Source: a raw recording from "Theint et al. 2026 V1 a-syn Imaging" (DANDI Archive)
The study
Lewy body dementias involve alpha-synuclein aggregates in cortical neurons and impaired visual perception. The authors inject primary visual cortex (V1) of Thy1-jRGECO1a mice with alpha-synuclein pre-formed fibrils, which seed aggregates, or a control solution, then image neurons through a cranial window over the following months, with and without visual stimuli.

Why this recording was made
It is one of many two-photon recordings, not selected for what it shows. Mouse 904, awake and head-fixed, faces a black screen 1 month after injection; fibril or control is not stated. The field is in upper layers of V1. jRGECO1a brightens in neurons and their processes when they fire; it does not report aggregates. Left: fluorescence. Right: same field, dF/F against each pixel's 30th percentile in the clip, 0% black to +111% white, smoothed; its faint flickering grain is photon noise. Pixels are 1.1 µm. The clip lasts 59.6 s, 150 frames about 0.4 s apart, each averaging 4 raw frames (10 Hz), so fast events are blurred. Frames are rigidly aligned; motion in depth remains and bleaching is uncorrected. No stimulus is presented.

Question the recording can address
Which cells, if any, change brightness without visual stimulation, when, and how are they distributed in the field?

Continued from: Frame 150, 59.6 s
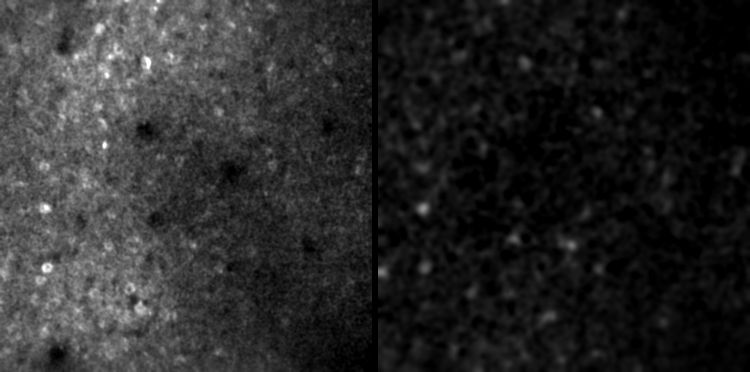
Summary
In upper-layer V1, neurons keep exchanging recurrent and long-range input without a stimulus. Spikes admit calcium, which jRGECO1a reports as brightening; in Thy1 mice the signal halves within 0.2 s (PMC6181368), so cells bright for a second or more kept spiking. Over this minute, spontaneous firing was sparse and kept changing hands: a soma between the central vessels at 0.0 s, a lower-left one at 1.2–2.0 s, then scattered cells in turn. Near-silent moments, as at 7.2, 14.4, 21.6–22.4, 29.2, 36.4, 42.0–43.2, 54.4 and 55.6–56.4 s, alternated with joint bursts at 11.2, 23.2, 24.8, 29.6, 46.4 and 56.8 s. The number of active cells varied more than independent firing would give, consistent with fluctuating shared drive. Within bursts, cells often peaked or stopped at different times, so each probably combined that drive with its own input. Neuropil and many cells also rose abruptly around 17.6, 36.8 and 48.4 s. Rings smeared strongly in the first two, with sideways movement evident around 15–18 s, and only slightly in the third. Movement-related drive may have contributed, but behaviour was not recorded.

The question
Largely answered. Many neurons, over a hundred, brighten without visual stimulation, but a median of only about four do so in any frame. They are scattered across the field, found most often toward the brighter upper left, where detection is easier. Neighbours were no more correlated than distant cells. Isolated activity is clearest at 1.2–2.0, 13.6 and 28.8 s; joint bursts are clearest at 11.2, 29.6 and 46.4 s, with crisp rings. Changes at 14.8–18.0 and 36.8–37.2 s are confounded by tissue movement. Field-wide rises could also include illumination changes. Spike timing and coupling remain unresolved, and without the treatment or a control nothing can be attributed to alpha-synuclein.

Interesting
1. A few neurons fire repeatedly: the soma between the central vessels peaks at 0.0, 19.6, 20.8, 38.0, 48.8 and 51.2 s, probably also at 15.2, 17.2 and 36.8 s; a left-edge neuron and one above the central vessels also recur. They could have stronger input or higher excitability. Repetition is fairly certain, its cause is not. Longer recordings over several days, with targeted patch recording, would test whether this is stable.

2. Some neurons fire while neuropil is at or below baseline (28.8, 47.6–48.0 and 58.0 s), whereas others join population rises. The number of active cells tracks neuropil only moderately (correlation about 0.5). These could be weakly and strongly population-coupled cells. Confidence is low to moderate, because one cell may do both. Correlating neuropil-corrected traces with population activity, at the raw frame rate, would test it.

3. A right-edge soma and one below and right of the central vessel rise together at 27.2 and 29.6 s, despite their separation. Their traces correlate more than time-shifted copies do (0.38, against 0.18 for the 95th percentile), but the pair was picked because it coincided, and the cells fire apart at 24.0, 38.4 and 40.8 s. Shared input is possible; confidence is low. Testing the same pair in other recordings, then two-photon stimulation of one cell, would test for co-activation and direct influence.

